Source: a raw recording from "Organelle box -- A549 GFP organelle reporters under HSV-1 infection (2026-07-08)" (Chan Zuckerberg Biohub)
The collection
Live A549 human lung adenocarcinoma cells, each well carrying one GFP-tagged organelle marker, are filmed uninfected or with mCherry-tagged herpes simplex virus 1 (HSV-1) at MOI 3, to record organelles, cell shape, nuclei and virus signal together. For this marker there are 21 infected fields (wells B5, C5) and 14 uninfected fields (A5, D5). This field was not chosen for what it shows and may be uneventful.

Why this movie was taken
It is one infected field. Top left, GFP-ATP1B3 (plasma membrane marker), the archive's maximum projection, which may not span the cells' whole depth. Top right, label-free phase, one plane. Bottom left, the virus's mCherry, which fills infected cells, one plane. Bottom right, Hoechst (DNA), one plane. Spinning-disk confocal, 0.351 µm per pixel. Only 7 frames, at 0, 3, 6, 9, 12, 15 and 18 h after virus was added; cells can move, divide or detach unseen between frames. Fluorescence is reduced in size and shown at gamma 0.7 with fixed contrast; the brightest parts can saturate. Bleaching, drift and focus are uncorrected. Fields of one well may overlap and are not independent replicates.

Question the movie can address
What, if anything, happens to the virus signal, ATP1B3 marker, cell shape and nuclei over 18 h, and how does this compare with uninfected fields?

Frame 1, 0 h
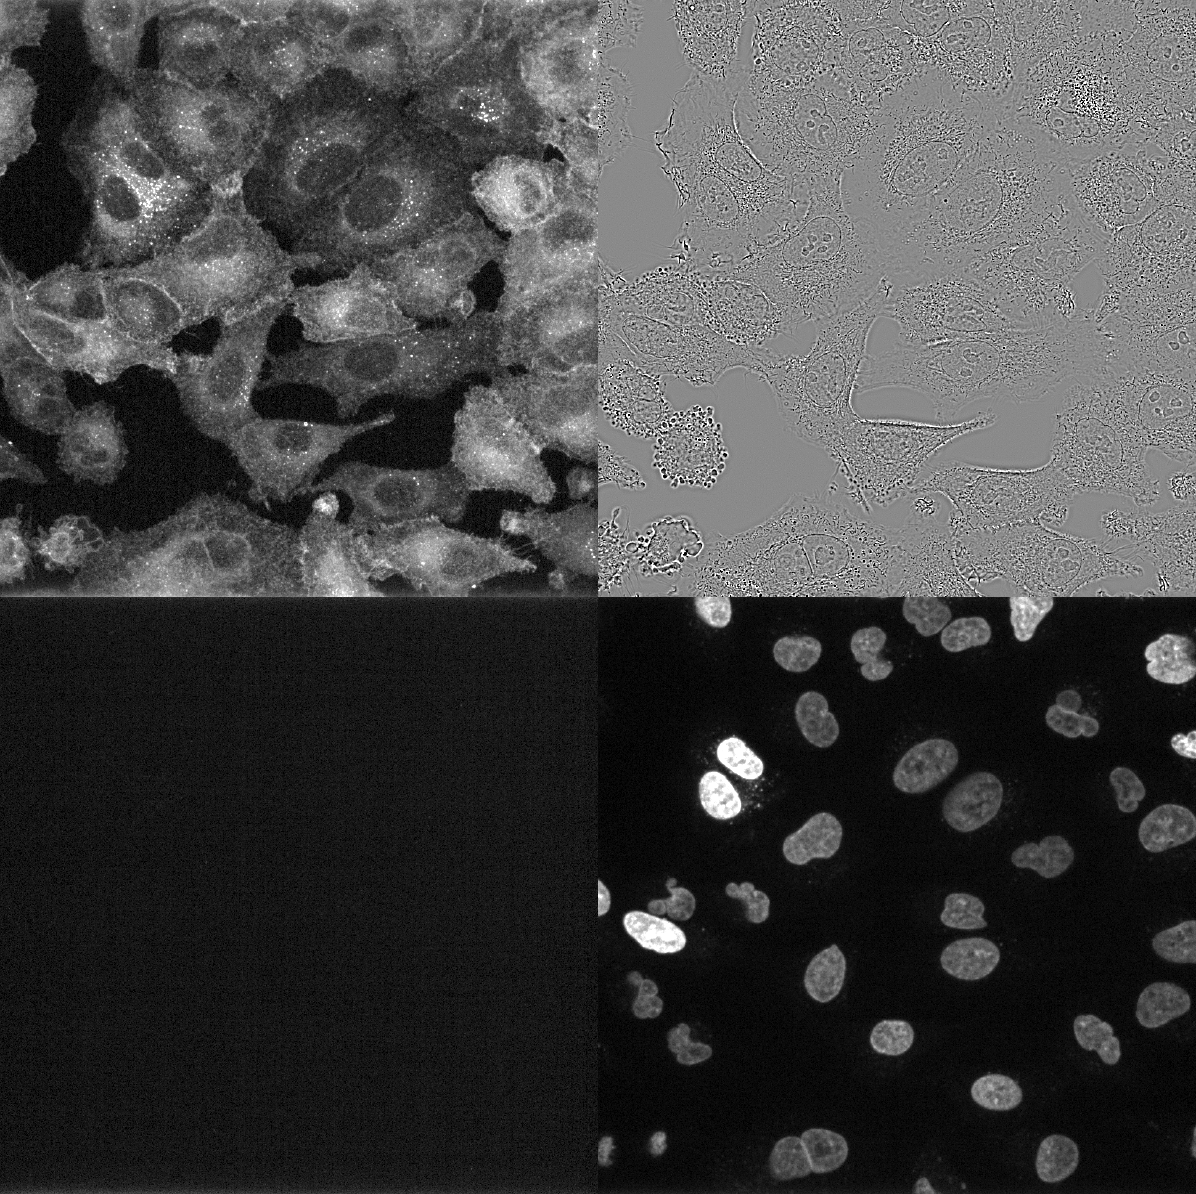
These A549 lung epithelial cells have just met HSV-1, and what follows will test how infection remodels their surface, shape and nuclei. ATP1B3 is the β3 subunit of the Na,K-ATPase; β subunits help the catalytic α subunit fold and leave the ER, and the assembled pump then exchanges Na⁺ for K⁺ at the plasma membrane. HSV-1 is known to fuse with the cell, send its capsid along microtubules to a nuclear pore and replicate its DNA in the nucleus. New mCherry therefore needs time to accumulate, and its absence now fits a culture before detectable viral expression; it does not show which cells have taken up virus.

Most cells are spread and attached in an incomplete monolayer, with ATP1B3 outlining edges, contacts and fine protrusions. Perinuclear puncta in several cells are probably endosomal or secretory pools of the marker. Nuclei exclude it and mostly show textured chromatin with nucleoli evident in phase.

The culture is already uneven: several nuclei are lobed, a few are much brighter with Hoechst, perhaps from differing DNA content or dye uptake, and a few cells toward the lower left are rounded with blebbed margins. With no viral signal yet, these features cannot simply be credited to infection later.

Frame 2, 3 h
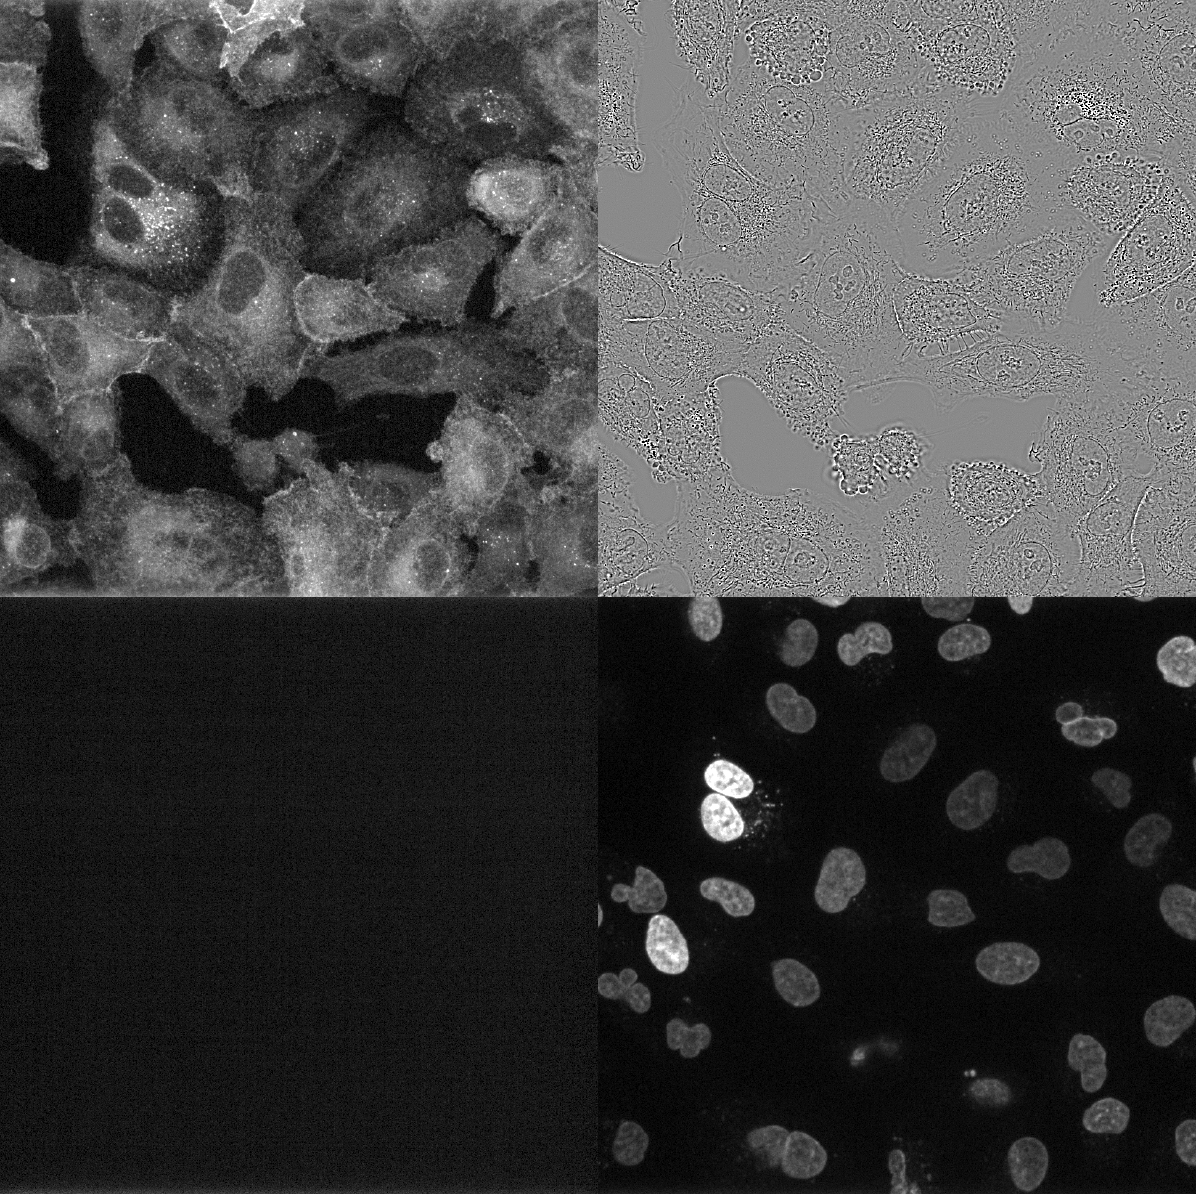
HSV-1 has not yet produced detectable mCherry, so infection remains undetected rather than excluded, while the epithelial cells keep remodelling. Many have shifted or changed shape, and most still adhere with textured interphase nuclei and ATP1B3 at margins and contacts.

The spindle-shaped cell bordering the central gap appears to have retracted into two blebbed, rounded bodies, with a faint ATP1B3-positive fibre where its arm had extended. Its DNA now looks small, dim and out of focus, as expected if rounding lifts the nucleus above the focal plane; early death, detachment or a division missed between frames are alternatives. A nearby cell has also contracted and blebbed around an irregular nucleus.

Rounding is not always terminal: the blebbed lower-left cell with the lobed nucleus seems to have respread against its neighbours. The binucleate cell keeps its perinuclear ATP1B3 puncta, and Hoechst puncta lie on the same side, probably dye in endolysosomes. Uninfected fields also contain occasional rounded cells at this age, and the sheet here has not yet lost ground, so none of this can be assigned to HSV-1.

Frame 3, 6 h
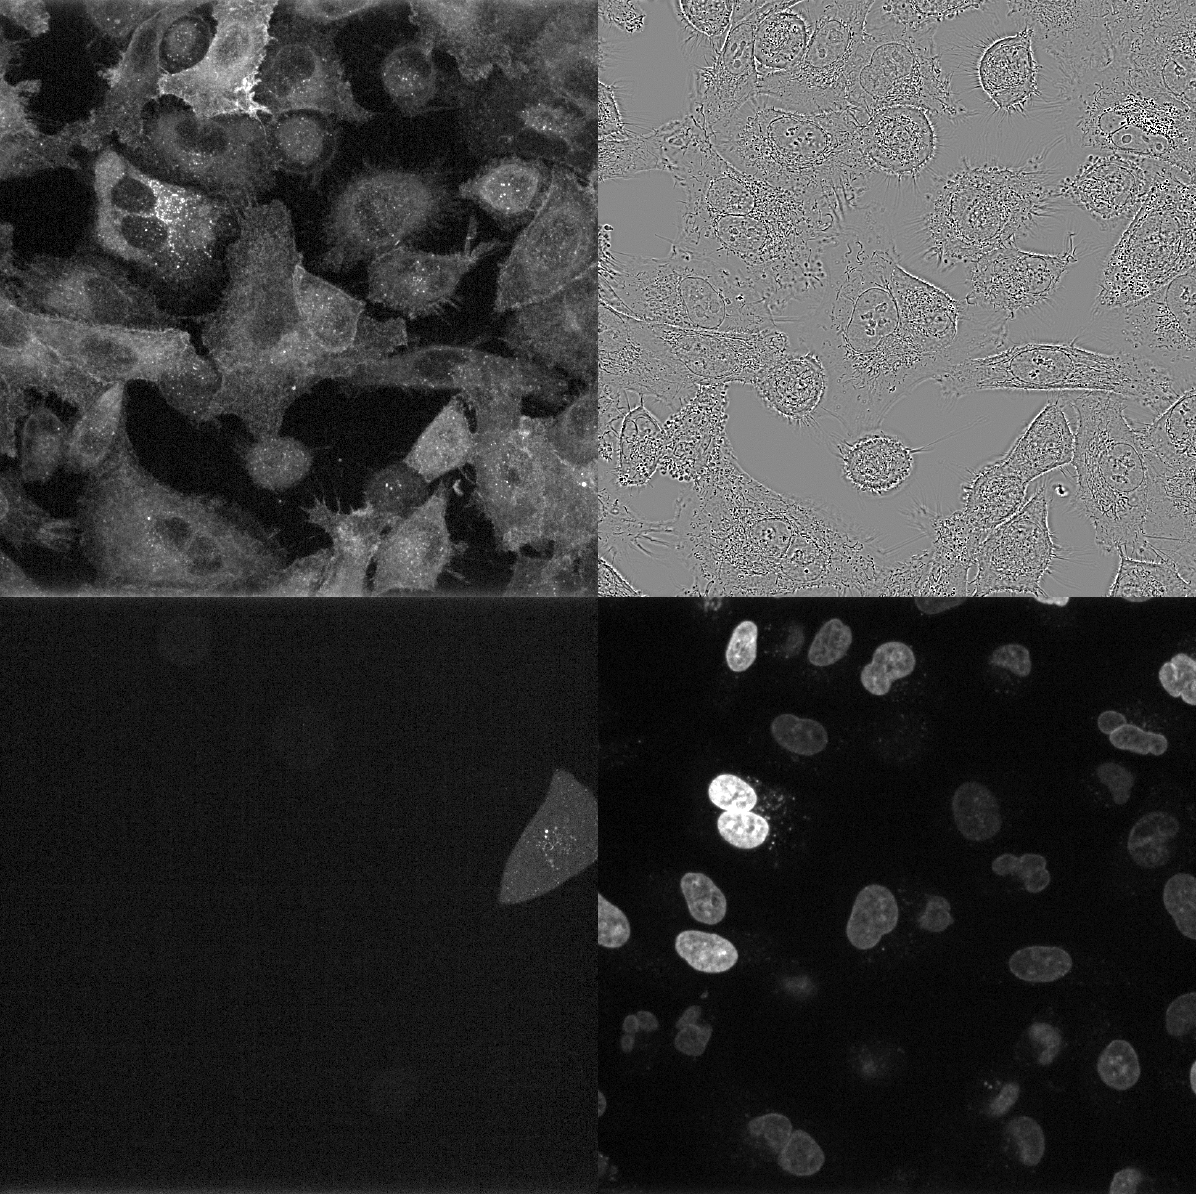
HSV-1 has now switched on detectable gene expression in at least one cell, so infection is visible but very uneven at a time when most cells remain below detection. Near the right edge, an angular cell is filled with mCherry and carries brighter perinuclear puncta, perhaps vesicular or aggregated mCherry; they cannot be called virions. It stays spread with ATP1B3 at its margin, and its nucleus has patchier Hoechst, which could reflect early replication compartments displacing chromatin but is not proof.

Three rounded cells have barely detectable mCherry, and their Hoechst is dim or blurred, probably because rounding lifts their nuclei out of the plane. Many cells have withdrawn, widening gaps and leaving fine fibres, whereas uninfected fields are closing their gaps by this time. That contrast makes an infection effect likely at the level of the culture. HSV-1 is known to disturb adhesion and actin, but several rounded cells lack visible mCherry, so rounding does not track reporter level.

The two blebbed bodies in the central gap now appear as one compact, tethered cell that is still attached.

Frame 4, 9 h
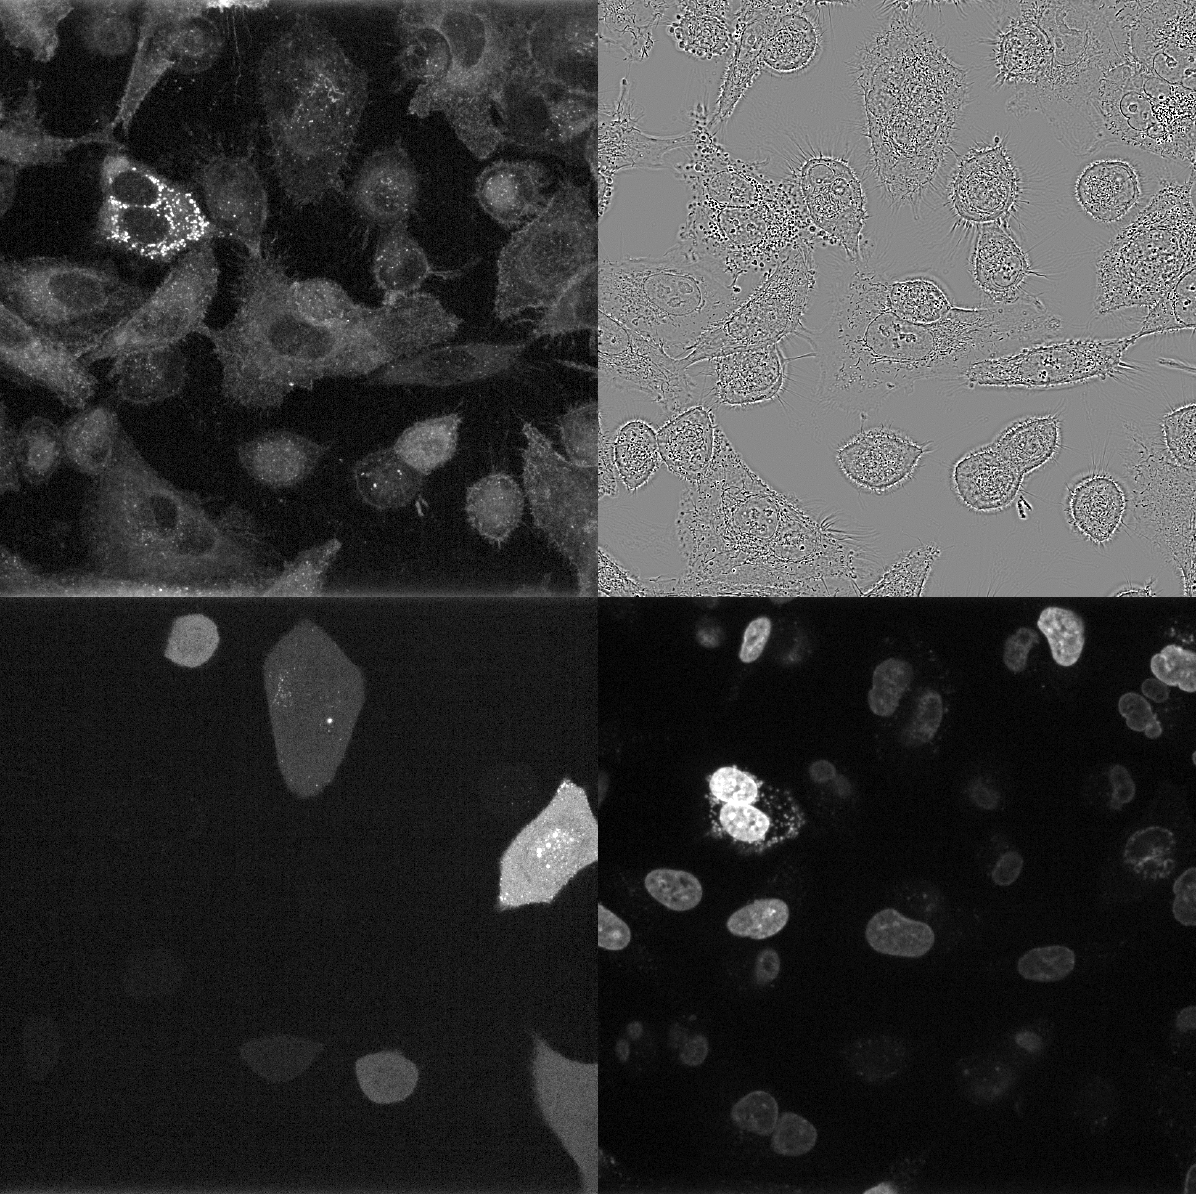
HSV-1 gene expression has accelerated and now reaches more cells, though it remains patchy, while the sheet breaks up around them. The right-edge cell has filled with much more mCherry and larger puncta, while its Hoechst has shifted toward the nuclear rim around a darker interior. This margination strengthens the reading of expanding replication compartments, which displace host chromatin outward (PMC6832731). Two of the faint rounded cells at 6 h are now clearly positive, so that weak signal was probably real early expression.

The third faint cell's place, near the top, is taken by one mCherry-filled outline with two nuclei, where that rounded cell lay beside a spread, mCherry-dark one. The reporter is even from end to end, which suits fusion into shared cytoplasm; overlap or an unseen rearrangement could still explain it.

The culture loses more contact area in this interval than in any other, and ATP1B3 falls to about half its starting level, in positive and dark cells alike. Uninfected fields stay spread and keep about two thirds or more, so bleaching alone does not explain the drop.

The mCherry-negative binucleate cell has contracted, concentrating ATP1B3 in very bright vesicle-like puncta as its Hoechst puncta increase. This suggests endolysosomal accumulation or stress rather than an effect attributable to HSV-1.

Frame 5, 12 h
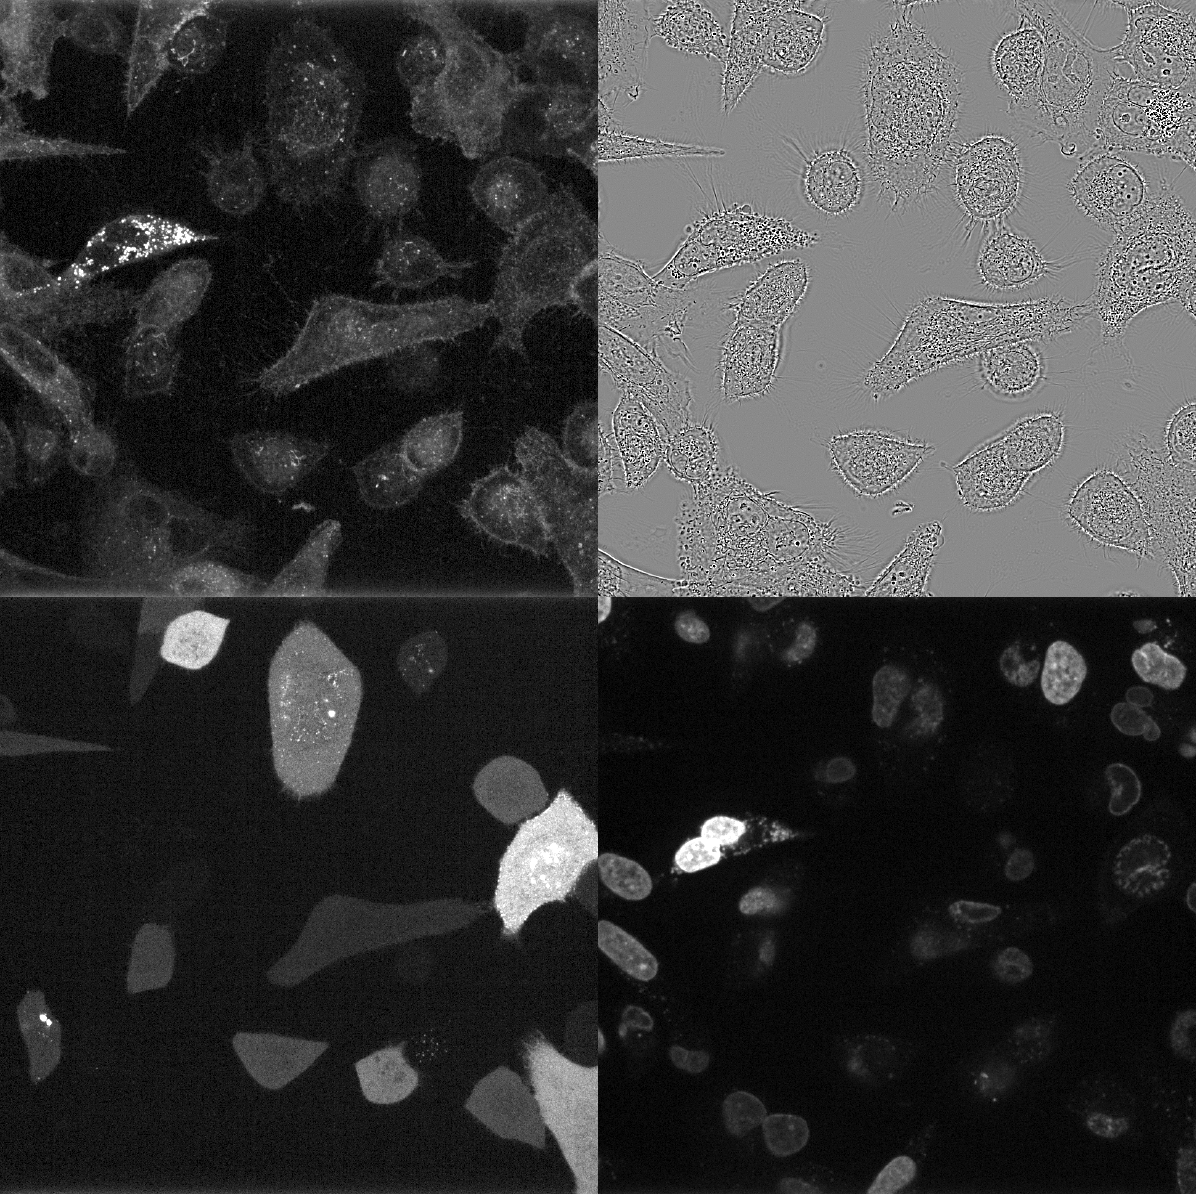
HSV-1 gene expression is spreading through the field. The first positive cells have accumulated more mCherry, and several previously dark or barely detectable cells now fill with it, so nearly half the nuclei lie in positive cells. At MOI 3 this could be delayed primary infection, although early spread from neighbours is possible by 12 h.

The rounded cell touching the right-edge cell is now clearly positive, and its nucleus is a hollow Hoechst rim. The right-edge nucleus has broken, peripheral chromatin around a darker interior. Both fit replication compartments displacing host DNA, though compartments are unlabelled.

The central spread cell, which had a rounded cell perched on it, now appears as one elongated, weakly positive outline with two nuclei and even mCherry throughout. With the two-nucleus cell near the top, this is a second candidate for fusion, though overlap is not excluded.

Beside a positive lower cell, its partner shows mCherry puncta with little or no diffuse signal, perhaps material taken up from outside or its own early, aggregated reporter.

ATP1B3 still outlines margins, including on bright positive cells, but has fallen to about a third of its starting level. Uninfected fields keep more than half, so the marker is declining broadly. The punctate binucleate cell has elongated and stays mCherry-negative.

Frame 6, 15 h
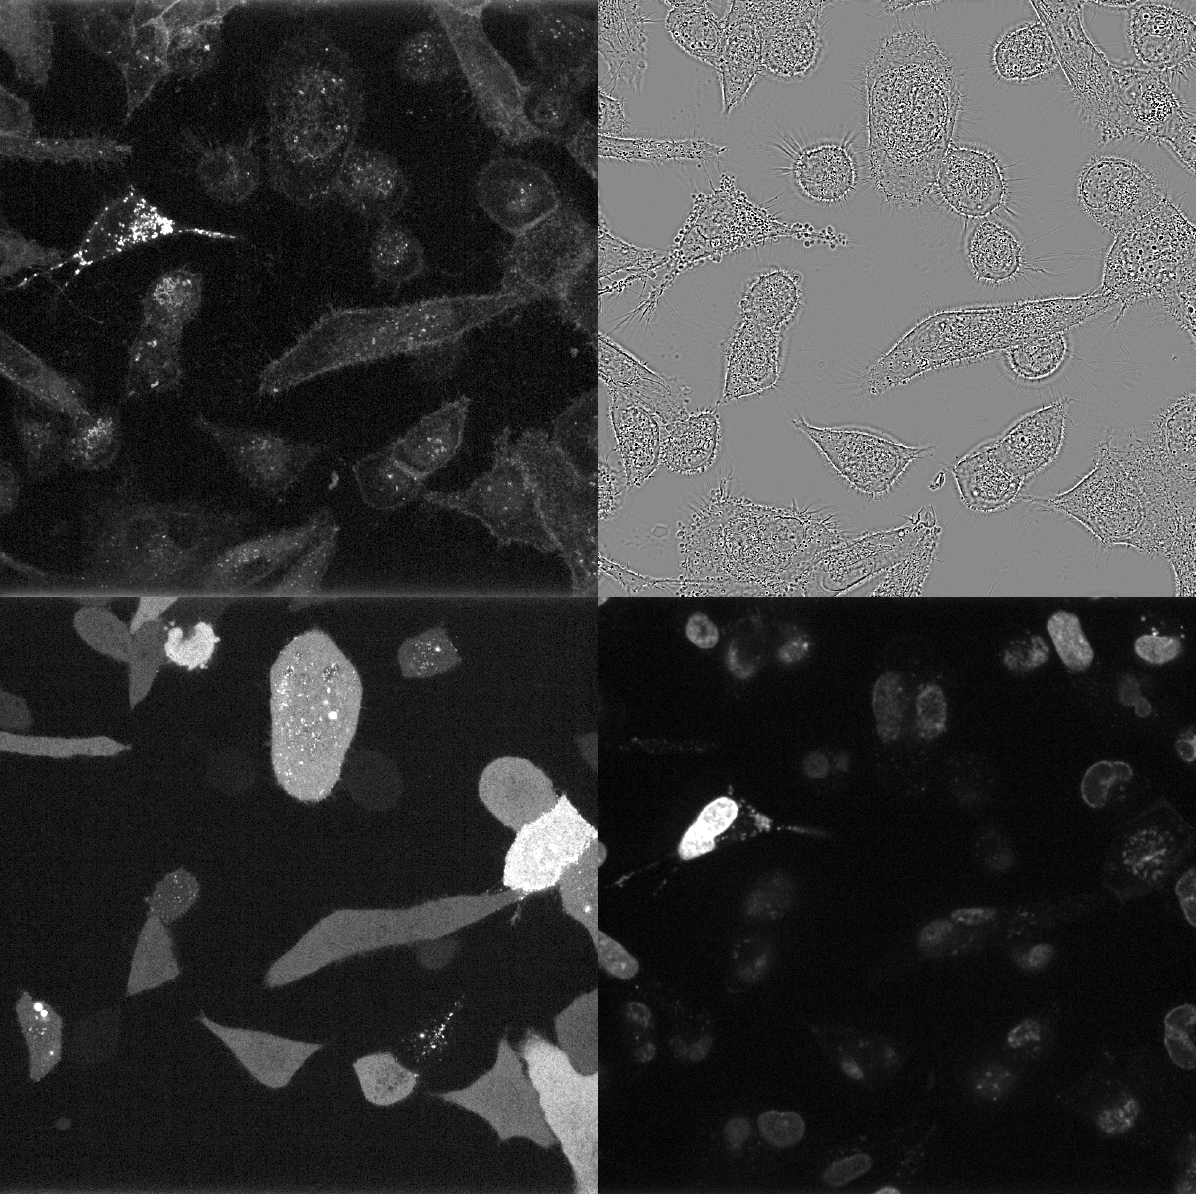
HSV-1 gene expression is still climbing in cells already infected and is appearing in further neighbours. The rounded cell against the right-edge cell, the two-nucleus cell and the elongated central cell all carry more mCherry, while two rounded upper-central cells are now faintly positive. By 15 h this could mix slow primary infections with secondary spread.

Reporter level still does not dictate shape: the positive triangular cell and a lower-right cell have extended pointed arms, so infected cells can still remodel their adhesions. The bright cell near the top left shows mCherry only as a crescent, yet phase still shows a rounded, intact-looking cell pressed against its neighbours, so displaced cytoplasm is likelier than breakdown.

The right-edge cell's chromatin remains broken into strands and patches. The lower cell's partner has brighter mCherry puncta and now a faint haze between them, while its nucleus has turned patchy and its ATP1B3 has dropped. Infection of its own is therefore at least as likely as uptake. ATP1B3 persists at margins and marks contacts in two positive pairs, where apposed membranes add signal. The mCherry-negative binucleate cell has drawn out beaded processes, suggesting stress without detectable viral expression.

